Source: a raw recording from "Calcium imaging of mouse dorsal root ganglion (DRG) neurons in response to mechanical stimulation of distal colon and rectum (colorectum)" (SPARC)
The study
The authors record from mouse dorsal root ganglia (DRGs, T12 to S1), kept ex vivo and still connected to the colorectum, to characterise how colorectal sensory neurons respond to mechanical and chemical stimuli and where they lie in the ganglia.

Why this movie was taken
It is one of many recordings, made ganglion by ganglion and stimulus by stimulus. This is the L5 DRG of a male, 18 weeks, zymosan group. The file name suggests graded colorectal distension (15 to 60 mmHg), but this is not certain; onset times are not recorded. VGLUT2 sensory neurons express GCaMP6f (brighter when calcium rises); only a small share of a ganglion's neurons serve the colon. Top: widefield fluorescence, reduced in size. Bottom: the same field, aligned, showing each spot's rise over its baseline relative to its surroundings (black none, white 4%), lightly smoothed in space and time. It hides changes shared by the whole field; focus shifts, movement or debris can also light it up, and rings or crescents are probably dust. The 175 frames (0 to 34.8 s) are one in 12 of 2100, so brief events can be missed. Scale not recorded; the record's pixel size and frame rate do not fit this file.

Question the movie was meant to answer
Do any neurons in this ganglion change their calcium signal during the recording, and if so, which and when?

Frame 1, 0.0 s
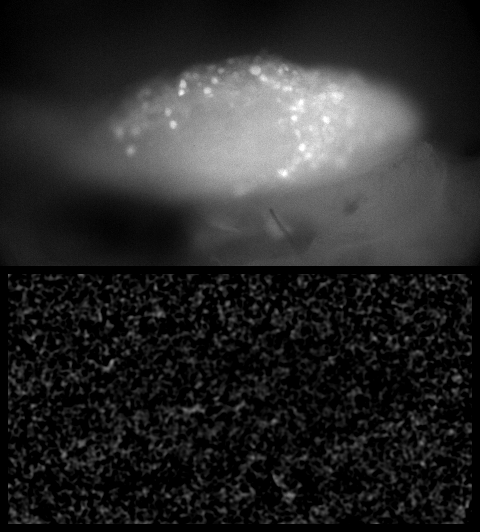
This is a whole L5 dorsal root ganglion, the swelling on the spinal nerve that houses sensory cell bodies. Each neuron sends one axon branch to the periphery, here in some cases the colorectum, and another toward the spinal cord. Stretching the gut wall opens mechanically gated channels in the endings. The resulting spikes travel up the axon and can invade the soma, where voltage-gated channels admit calcium and GCaMP6f brightens, typically rising fast and decaying over a second or so. The recording asks which somata do this, probably during distension. Zymosan is generally used to inflame or sensitise colonic afferents, but one ganglion cannot show that effect.

At present the ganglion appears quiet. Dozens of round somata stand out along its upper margin and in a band across one end, while the hazy middle is probably axon bundles and out-of-focus cells. The brightest somata need not be firing, since expression level, resting calcium and depth also set brightness. The rise map shows only faint mottling inside and outside the ganglion, with no soma-sized spot on a visible neuron; the streak below the ganglion lies near a dark fibre, so it is probably movement of debris.

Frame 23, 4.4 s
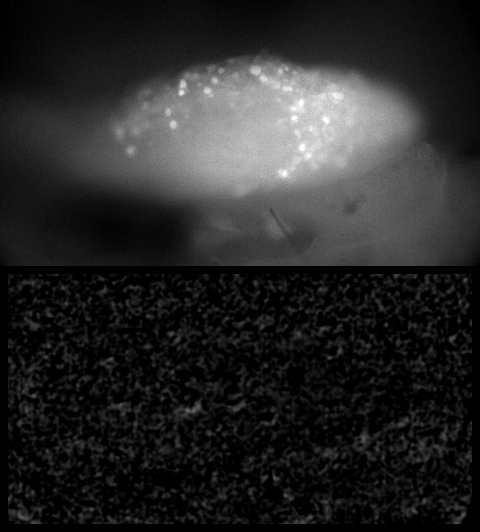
The ganglion stays quiet: no visible soma shows a calcium rise that stands clear of the background over these 4.4 s. The neurons along the upper margin and in the end band keep their brightness, so their steady glow still says nothing about firing. They also keep their places to within about 2% of a cell width, which makes this a good resting baseline.

What does light up in the rise map follows edges rather than cells. Around 2.2 s, a slanted streak at the ganglion's outer margin, near the end with few neurons, strengthens together with the dark fibre, while a faint line follows the lower margin. The streak and fibre then weaken. The somata do not shift at that moment, so a slight stir of the fibre or a small misalignment of these edges explains them better than neurons firing together. Two short curved marks in the hazy middle persist throughout with no soma on them, so they are probably dust.

Either no effective stimulus has yet reached these afferents, or few neurons here serve the colon; brief single-spike transients could also fall between sampled frames or below the noise.

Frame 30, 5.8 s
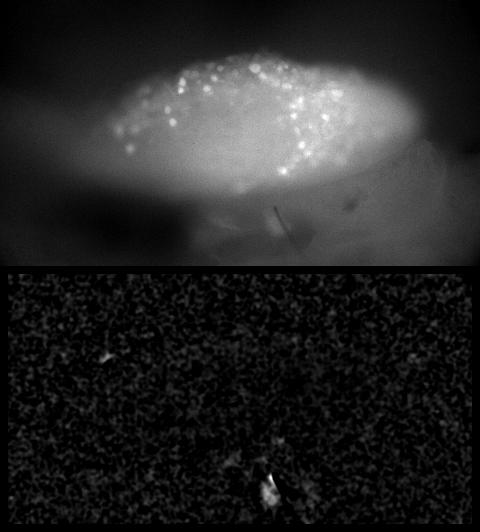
The ganglion's neurons still show no distinguishable calcium response, but the preparation has just been disturbed, and distension is now the likeliest cause. Between 5.4 and 5.8 s the somata move together toward the upper margin by a little over a quarter of a cell body, and slightly along the ganglion's long axis, away from its tapered end. At 5.8 s the whole field also dims by about 4%, outside the ganglion as well, so this is a change in the light reaching the camera, not a fall in neuronal calcium. A tug through the nerve and a step in light at the same instant would fit the switching on of a gut stimulus, although the record gives no onset time and bath flow could move the tissue too.

The strong signal that appears abruptly at 5.6 s hugs the dark fibre, which slides and tilts relative to the somata outside the ganglion, so it most likely reflects displacement rather than calcium entering a neuron.

A small mark beside the upper margin changes shape from 4.8 s onward without matching a visible soma; debris or an edge is likelier than a firing cell. The two curved marks in the hazy middle fade as the tissue moves, consistent with dust displaced by the alignment.

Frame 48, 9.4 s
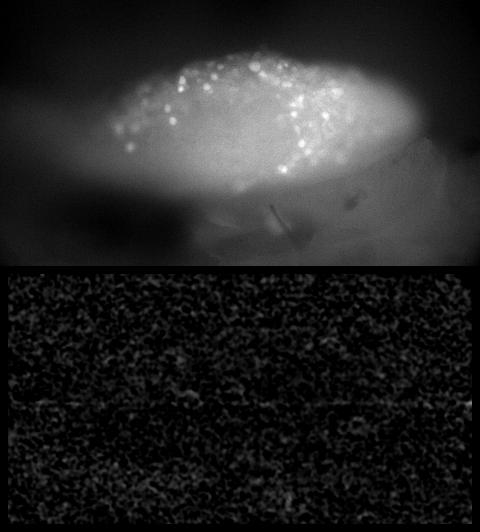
The ganglion's neurons remain without a detectable calcium response while the tissue stays displaced and then creeps farther. The field stays dim throughout, so whatever began at 5.8 s is still in force. The somata relax slightly until about 7.4 s, then drift together toward the upper margin, faster and faster, by about a quarter of a cell body by 9.4 s. Slow yielding of the nerve and connective tissue under a sustained pull could do this, as could bath flow. If the gut is being held distended, it is not driving a strong discharge in the somata visible here.

The strong signal at the dark fibre is gone by 6.4 s, leaving only faint mottling, as expected if the fibre slipped briefly.

At 8.8 to 9.4 s a curved mark appears in the hazy middle, near a bright soma but not on it. By 9.4 s a thin line also crosses the whole field, beyond the ganglion, so it cannot come from one neuron's calcium; residual motion or a camera artefact is likelier, and dust could explain the curve. The mark beside the upper margin flickers and then fades, still matching no soma.

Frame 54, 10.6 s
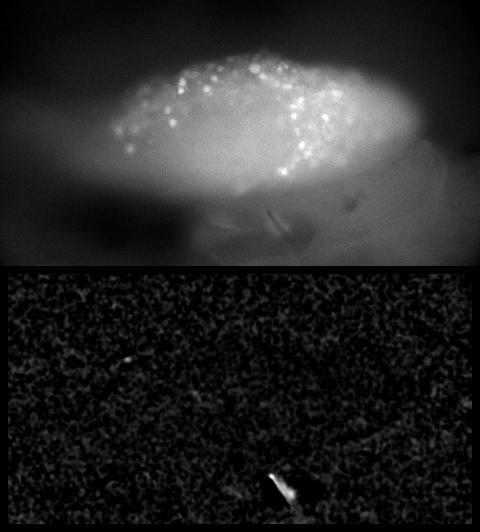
The ganglion is suddenly let go, and its neurons still show no calcium rise I can distinguish. The somata continue creeping toward the upper margin until 10.4 s, then by 10.6 s snap back by about half a cell body. In the same 0.2 s the whole field returns to its earlier brightness, ending a dim spell of about 4.8 s. A published ex vivo preparation of this kind distends the colorectum in 5 s pressure steps (PMC6513768), so this was probably the first step, now released. None of the visible somata followed it.

The dark fibre slides farther than the somata do. The strong streak that appears there at 10.4 s, probably spread slightly ahead of the movement by temporal smoothing, lies along the fibre's former position, so the fibre probably uncovered brighter tissue behind it; no neuron need have fired.

The curved mark near a bright soma gains several look-alikes by 10.2 s, one outside the ganglion, and all fade by 10.6 s as the tissue springs back. That strengthens the case for dust fixed in the optics. At 10.6 s the mark beside the upper margin briefly becomes a compact spot, but it still sits on no visible soma, so debris remains likelier than a responding afferent.

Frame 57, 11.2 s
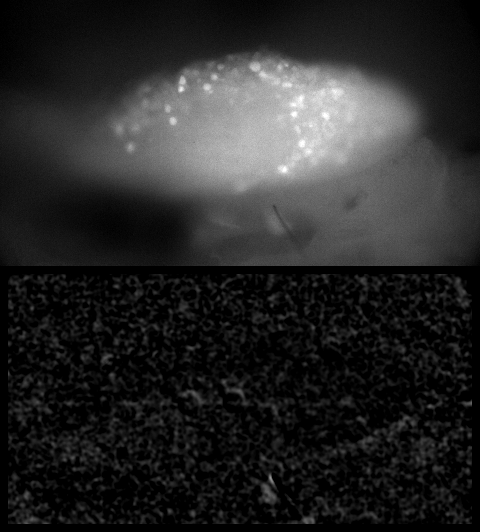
The ganglion's neurons still show no calcium rise I can distinguish, while the tissue keeps moving after the last jolt. Between 10.6 and 11.2 s the somata drift together by a small fraction of a cell body, and the dark fibre slides farther and comes into clearer view. The strong streak at the fibre shrinks by 10.8 s, and by 11.2 s a thin sliver and a dim patch beside the fibre remain, as expected if it is covering and uncovering the tissue behind it. This is continuing mechanical movement, perhaps tension on the nerve or bath flow, without evidence of afferent firing.

Two similar curved marks strengthen together in the hazy middle, with no matching somata. Their return as the tissue moves fits dust displaced by the alignment better than two neurons firing together. The compact spot by the upper margin, nearly gone by 10.8 s, remains unconvincing as a response. A faint band along the ganglion's lower margin follows the tissue edge, so it too probably reflects movement.

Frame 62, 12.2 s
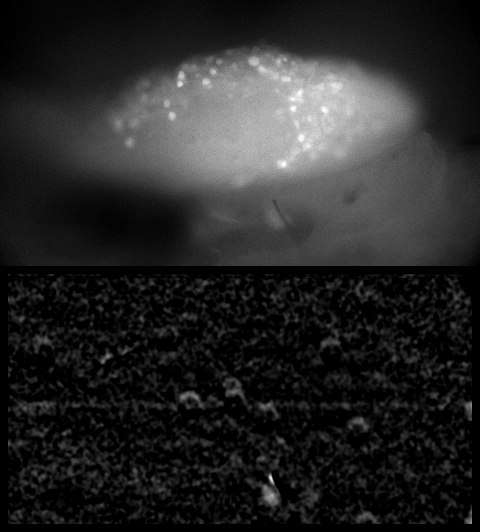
The ganglion's neurons still show no calcium rise I can distinguish, but the preparation lurches again, this time farther, probably as a second gut stimulus begins. The somata creep toward the upper margin by about a fifth of a cell body up to 12.0 s, then by 12.2 s move together by a further half cell body in that direction. They also shift by roughly a seventh of a cell along the long axis, away from the tapered end, more than at 5.8 s. They keep their relative positions, as expected if the whole ganglion is carried rather than its neurons excited. The field dims in the same step, inside and outside the ganglion, just as it did at 5.8 s. That pairing favours distension pulling through the nerve over chance bath flow, although the pressure was not recorded.

The dark fibre shifts slightly ahead of the somata by 12.0 s. The streak and patch beside it, gone by 11.8 s, return then and strengthen, so displacement again explains them.

Curved marks of similar shape now appear inside and outside the ganglion, including one near the end-band somata, and the line across the field strengthens. Their shared shape and timing favour dust displaced by the alignment over separate neurons firing, although a weak response beneath them could be hidden.

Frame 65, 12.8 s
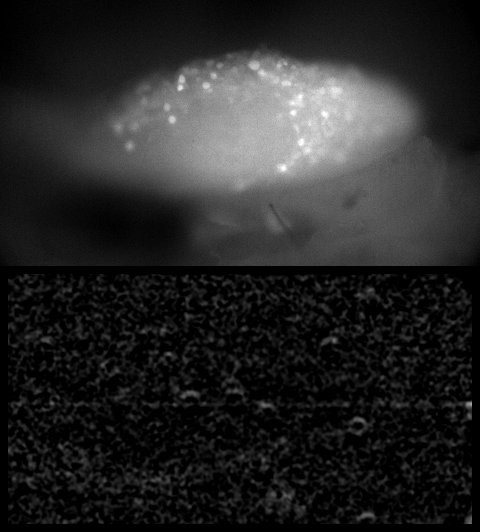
The ganglion springs back from its lurch but not from its stretch, and its neurons still show no calcium rise I can distinguish. From 12.2 to 12.8 s the somata move together away from the upper margin by about half a cell body, which undoes the whole 0.2 s lurch. Their smaller shift along the long axis, away from the tapered end, stays, and the field remains dim. The likeliest reading is that the stimulus continues, holding the nerve under a steady pull while the initial overshoot damps out in the soft tissue; bath flow could still contribute. The dark fibre goes back too but also slips sideways, so it is probably only loosely attached.

The streak beside the fibre has nearly vanished by 12.4 s, and the patch dims to faint mottling. The curved marks thin as the tissue returns, while one near the ganglion's lower margin opens into a ring with no distinct soma on it. Signals that change with position this way fit displaced edges and dust better than afferent firing.

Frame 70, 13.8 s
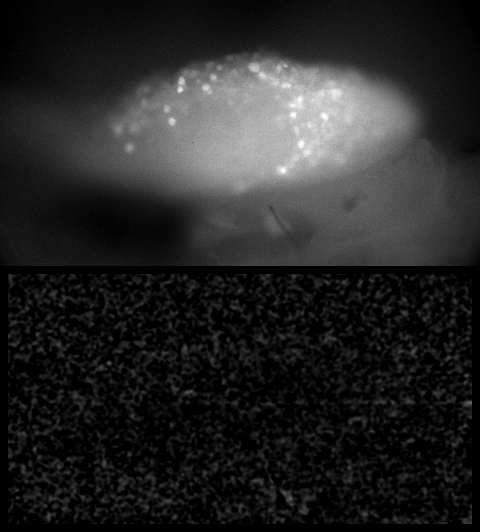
The ganglion keeps settling after its lurch, and its neurons still show no calcium rise I can distinguish. From 12.8 to 13.8 s the somata creep together in the same direction as the recoil, by about a quarter of a cell body, so the return is slowing. That fits viscoelastic nerve and connective tissue coming to a new balance, though bath flow could also carry it. The shift along the long axis does not relax and the field stays dim, so the probable second distension is still being held. The dark fibre now moves nearly in step with the somata, leaving only a weak sliver and patch at its edge from 13.4 s.

As the tissue settles, the curved marks and ring fade almost completely and the line across the field dims. Their loss together, inside and outside the ganglion, strengthens the case for dust displaced by the alignment. It also clears the view: no soma in the upper margin or end band emerges from beneath them, so the lurch left no lasting calcium rise, although a brief one could already have decayed.

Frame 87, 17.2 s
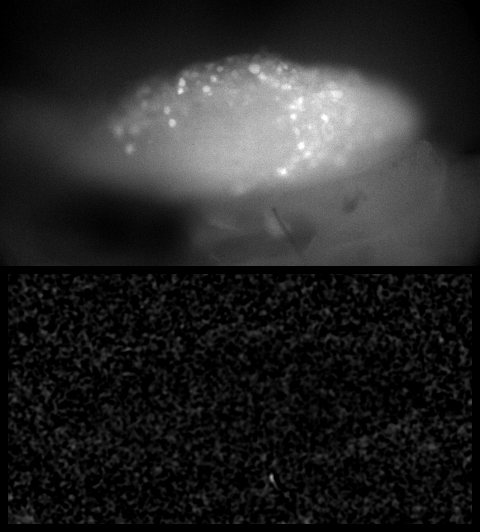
The ganglion is held still for several seconds and then released, and its neurons show no calcium rise I can distinguish. From 13.8 to 16.8 s the somata hardly move, their offset along the long axis persists, and the rise map falls to faint mottling. Motion can hardly mask a strong, sustained response here, so this silence is informative: the probable second distension drives no strong firing in the visible somata, perhaps because few of them serve the colon or because its pressure is below their threshold.

The hold ends at 17.0 to 17.2 s. The somata step away from the upper margin and back toward the tapered end, by about an eighth of a cell body in all, and the field returns to full brightness by 17.2 s, about 4.8 s after it dimmed. That again fits the 5 s pressure steps used in this kind of preparation (PMC6513768).

The dark fibre slides farther and sideways. The bright comma that appears then lies where its upper end used to be, so the fibre probably uncovered brighter tissue. The mark beside the upper margin returns weakly around 16.0 to 16.6 s and fades, still on no visible soma.

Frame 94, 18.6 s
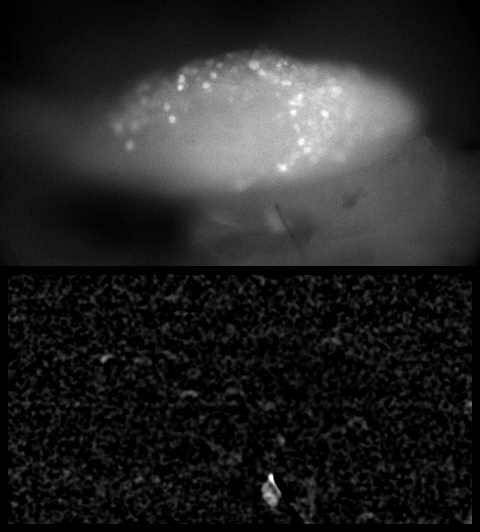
The neurons still show no convincing calcium response, but the ganglion is carried toward its upper margin again, probably as a third gut stimulus begins. The somata stay almost still until about 18.4 s, then by 18.6 s move together by a little over a third of a cell body, keeping their arrangement, and slip slightly along the long axis, away from the tapered end. The whole field dims in the same step. This is the third time a lurch and a dimming have come together, about 6.4 s after the last, so a timed stimulus pulling on the nerve is now much likelier than random bath flow.

The dark fibre and the pale tissue beside it produce the strongest signal, which appears by 18.4 s and strengthens. It lies outside the ganglion, so relative displacement is likelier than neuronal calcium entry. A faint band along the lower margin from 17.4 to 18.2 s also follows an edge.

One weak spot at 18.4 to 18.6 s lies near the brightest soma at the lower end of the end band. Several bright somata gain about 1% in contrast over their surroundings at the same instant. Loss of diffuse light over the field would do that, since haze dilutes bright cells less when it is weaker, so firing is not needed.

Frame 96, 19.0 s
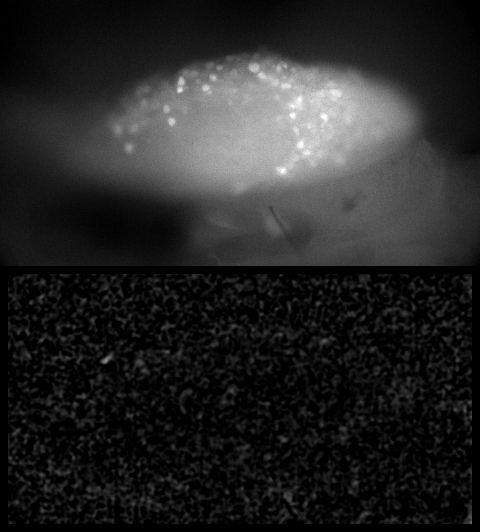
The ganglion recovers from its third lurch while the probable stimulus stays on, and its neurons still show no convincing calcium response. By 18.8 s the somata have moved together, away from the upper margin, by about a third of a cell body, undoing most of the displacement; they then hold nearly still to 19.0 s. They do not return along the long axis, where they slip a little farther from the tapered end, and the field stays dim. A quick overshoot that settles under a maintained pull fits this better than release of the pull. It came back faster than after 12.2 s, so slow tissue relaxation alone does not set the pace.

The dark fibre slides back sideways at the same time. The strong signal beside it dims by 18.8 s and is gone by 19.0 s, the lag probably being temporal smoothing, so the fibre has re-covered the pale tissue.

The weak spot near the brightest end-band soma loses its initial peak but does not vanish. A response in that cell would not have to switch on in step with the field, so changed light and position remain the better explanation. The mark beside the upper margin also persists, still on no visible soma.

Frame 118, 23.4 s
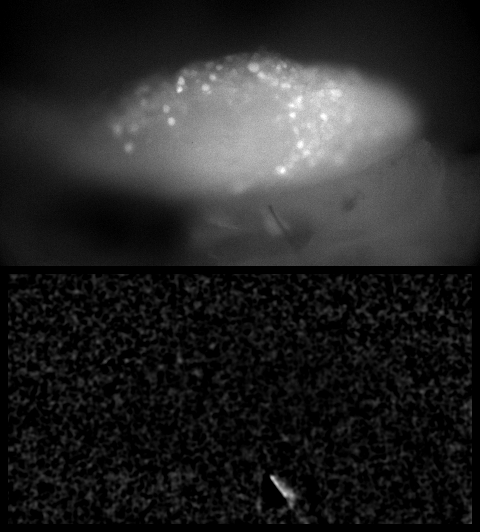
The ganglion is held nearly still for about 4.5 s in what is probably the third distension, and its neurons show no calcium rise I can distinguish. From 19.0 to 23.4 s the somata barely move, drifting only slightly farther along the long axis from the tapered end, and the field stays dim. A faint spot near the brightest end-band soma persists throughout, but it arrived in a single step with the dimming and stays flat, while other bright somata gain contrast alongside it. Spike-driven calcium would be expected to rise and fall with the cell's own firing, so reduced haze is the better explanation. With so little movement to mask it, a strong, lasting discharge of these visible neurons is unlikely, though weak or single-spike transients could still be missed.

At 23.4 s a strong streak lies along one side of the dark fibre, with a darkened area on its other side. That pairing fits a sideways slip uncovering paler tissue, but the fibre has not yet moved in the fluorescence itself, so temporal smoothing has probably spread the signal in time. The mark beside the upper margin fades, still matching no visible soma.

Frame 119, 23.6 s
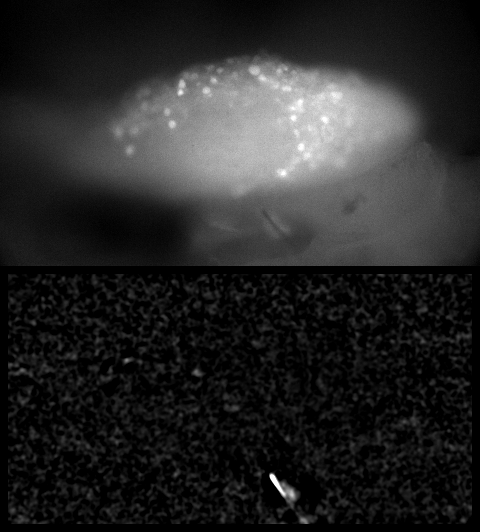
The probable third distension is released, and the neurons still show no calcium rise I can distinguish. Within about 0.2 s the somata move together away from the upper margin by roughly a third of a cell body and back toward the tapered end by about a tenth, keeping their arrangement, so the tissue is being carried rather than its neurons excited. The field regains its full brightness over the same moment, about 5 s after it dimmed. The direction and the brightening both match the releases at 10.6 and 17.2 s, which makes loss of a standing pull on the nerve likelier than a fresh tug or bath flow.

The dark fibre slips farther sideways than the somata move and exposes more of the pale tissue beside it. The streak intensifies there and a separate patch brightens alongside, which strengthens the uncovering explanation. Two small marks also appear, one near the upper margin and one in the hazy middle. Neither clearly matches a visible soma, and their arrival with the shift favours dust or misalignment over firing.

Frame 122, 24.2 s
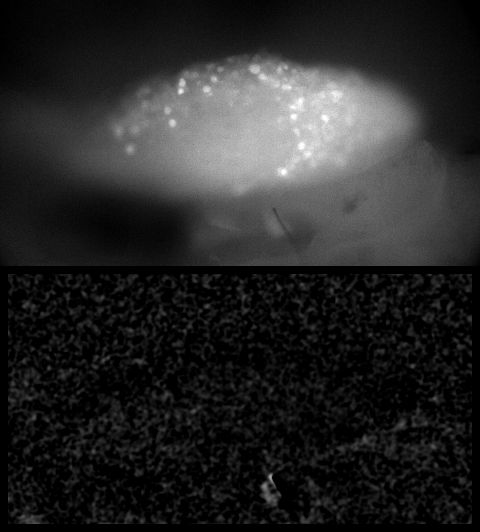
The ganglion settles after its quick shift, and its neurons still show no calcium rise I can distinguish. From 23.6 to 24.2 s the somata creep together toward the upper margin by only a small fraction of a cell body, recovering a little of the displacement, and none in the upper margin or end band brightens.

The dark fibre moves far more. By 23.8 s it jumps sideways across the pale tissue by more than a soma's width, then slips partly back by 24.0 s. A fibre moving this freely beside a nearly still ganglion is probably loose material swept by bath flow, although a local tug could also move it. The streak shrinks as a patch grows over the pale tissue now exposed on the fibre's other side, which strongly supports uncovering over calcium entry.

The two small marks fade by 24.0 s without settling on a soma, as expected of misalignment. A faint band persists along the lower margin, probably residual displacement of that edge.

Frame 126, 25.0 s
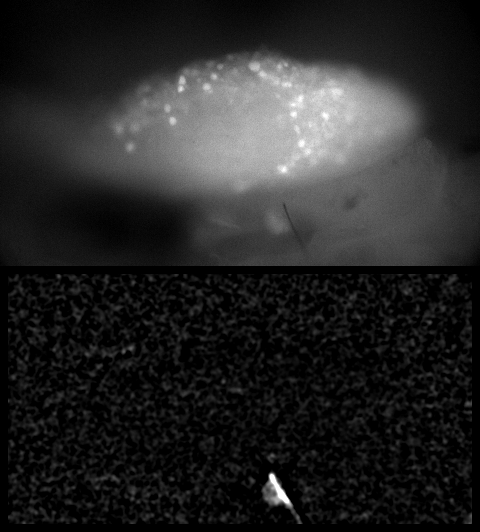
The ganglion is drawn toward its upper margin once more, probably at the start of a fourth gut stimulus, and its neurons still show no calcium rise I can distinguish. The somata creep only slightly until 24.8 s, then by 25.0 s move together by about a quarter of a cell body, which carries them past where they lay before the 23.6 s shift. The whole field begins to dim at 25.0 s, about 6.4 s after the previous dimming. The somata keep their arrangement, so a renewed pull on the nerve is more plausible than excitation, with bath flow a weaker alternative.

The dark fibre springs sideways by more than a soma's width in the same 0.2 s, far more than the ganglion moves. The intense streak lies along the fibre's former position, so it marks tissue just uncovered; its start at 24.8 s, before the visible jump, probably reflects temporal smoothing.

The faint band along the lower margin fades as the ganglion moves, which supports displacement. A weak row of specks now follows the upper margin at the end with few neurons, without matching individual somata, so it too is probably edge movement.

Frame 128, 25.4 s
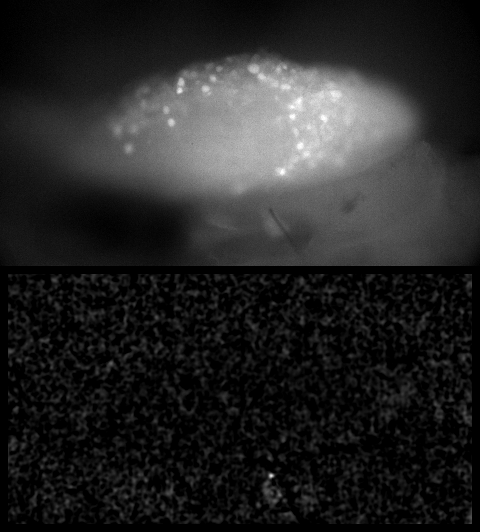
The ganglion settles into a new stretched position, and its neurons still show no calcium rise I can distinguish. By 25.2 s the somata have moved back from the upper margin by roughly a quarter of a cell body, cancelling the excursion at 25.0 s. In the same step they slide along the long axis, away from the tapered end, by nearly a fifth of a cell, and they stay there to 25.4 s while the field becomes fully dim. The offset is larger than at the corresponding point of the three earlier dim spells. Distension steps of rising pressure, pulling harder on the nerve each time, would explain that, though the pressures are not recorded and tissue creep could add to it.

The dark fibre swings back in the same step by well over a soma's width. It re-covers the pale tissue, so the streak shrinks by 25.2 s and by 25.4 s leaves only a small spot at the fibre's tip and a dim patch.

A faint, diffuse haze appears over the ganglion's tapered end, beyond the main end band. It outlines no soma and barely exceeds the mottling, so slight tissue displacement or refocusing is likelier than firing. The specks along the upper margin fade, as expected of edge movement.

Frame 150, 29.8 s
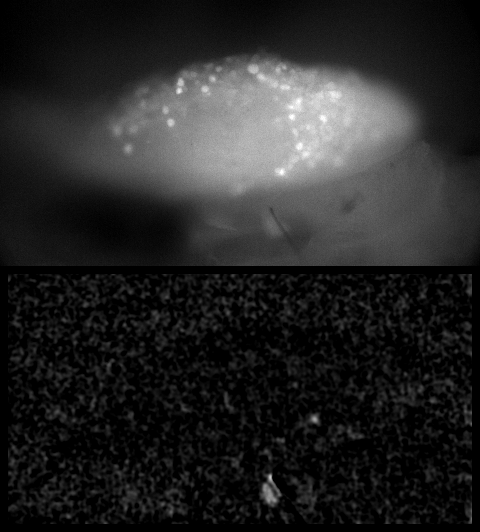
One neuron in the lower end band raises its calcium, the only convincing response so far, about 3 s into the probable fourth and strongest distension. A compact, roughly soma-sized spot is absent at 27.6 and 28.0 s, appears at 28.2 s, peaks near 29.0 to 29.2 s and is declining by 29.8 s. The same spot of tissue brightens in the fluorescence itself, by nearly 4% over its surroundings. The somata barely move and the field's light stays steady, so neither displacement nor the dimming explains it. A rise over about 0.8 s fits a run of spikes with calcium accumulating in the soma. It sits beside a bright soma, probably on a dimmer neighbour.

In a similar preparation from untreated mice only 7 of 791 colorectal afferents lay in L5, and all were high-threshold (PMC6513768). One cell answering only the last step would fit that, but a delay of 3 s is long, so spontaneous firing or a neuron serving another organ is possible.

A weaker spot at the brightest end-band soma returns by 25.6 s and persists with the dim light, which fits changed haze or position rather than firing. The streak and patch beside the dark fibre persist, fitting tissue left uncovered.

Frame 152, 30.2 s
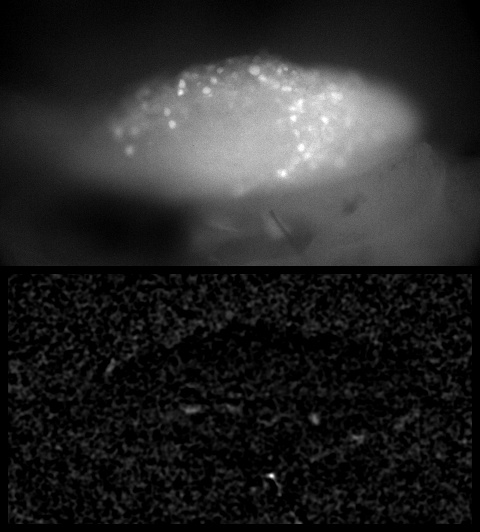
The probable fourth distension is released, while the responding neuron in the lower end band goes on clearing its calcium. By 30.0 s the somata have moved together, away from the upper margin and back toward the tapered end, by roughly a quarter of a cell body, and by 30.2 s the field regains its brightness. The long-axis return is the largest of the four releases, as expected if this pull was the strongest.

The neuron's compact spot falls smoothly across this jump, still clear at 30.0 s, then dimmer and a little elongated by 30.2 s. It keeps its place on the tissue to within a small fraction of a cell while the tissue slides beneath the camera, so dust fixed in the optics is ruled out as its source. Its decline began before the release and does not step with it, which fits calcium clearance after a run of spikes better than refocusing, although attached debris cannot be fully excluded.

No other soma joins it convincingly. Flat marks in the hazy middle, one near the lower margin toward the tapered end and the mark beside the upper margin strengthen with the shift, so misalignment is likelier. The dark fibre slips relative to the ganglion; the patch beside it disappears by 30.2 s and its tip leaves a bright comma, as expected of covering and uncovering.

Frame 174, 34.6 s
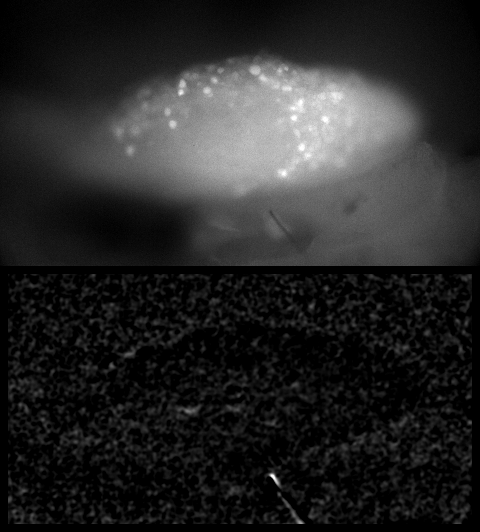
The responding neuron in the lower end band sinks most of the way to baseline, so its calcium load is largely cleared. Its brightness over its surroundings decays with a time constant of about 1.4 s. By 31.0 s the spot is faint, and from about 31.6 s only a residue of roughly 0.7% above its starting level is left, weakly and intermittently visible to 34.6 s. Slow extrusion and mitochondrial release of calcium could leave such a tail, but so could the ganglion's changed position, and a faint ring near the site at 32.4 s shows that such marks can arise there. The event does not recur. Its rapid rise and exponential-like fall are what a short run of spikes would give.

No other soma brightens while the ganglion stays almost still and the field light steady, so the end of the probable last distension leaves no strong, sustained discharge among the visible neurons.

The flat marks in the hazy middle persist on no soma, and a thin line grows along the upper margin by 33.8 to 34.6 s, so both probably reflect residual misalignment. The streak at the dark fibre nearly vanishes at 31.6 s and returns by 32.4 s, as expected of slipping.

The recording has therefore shown one probable response, without a confirmed colonic origin.

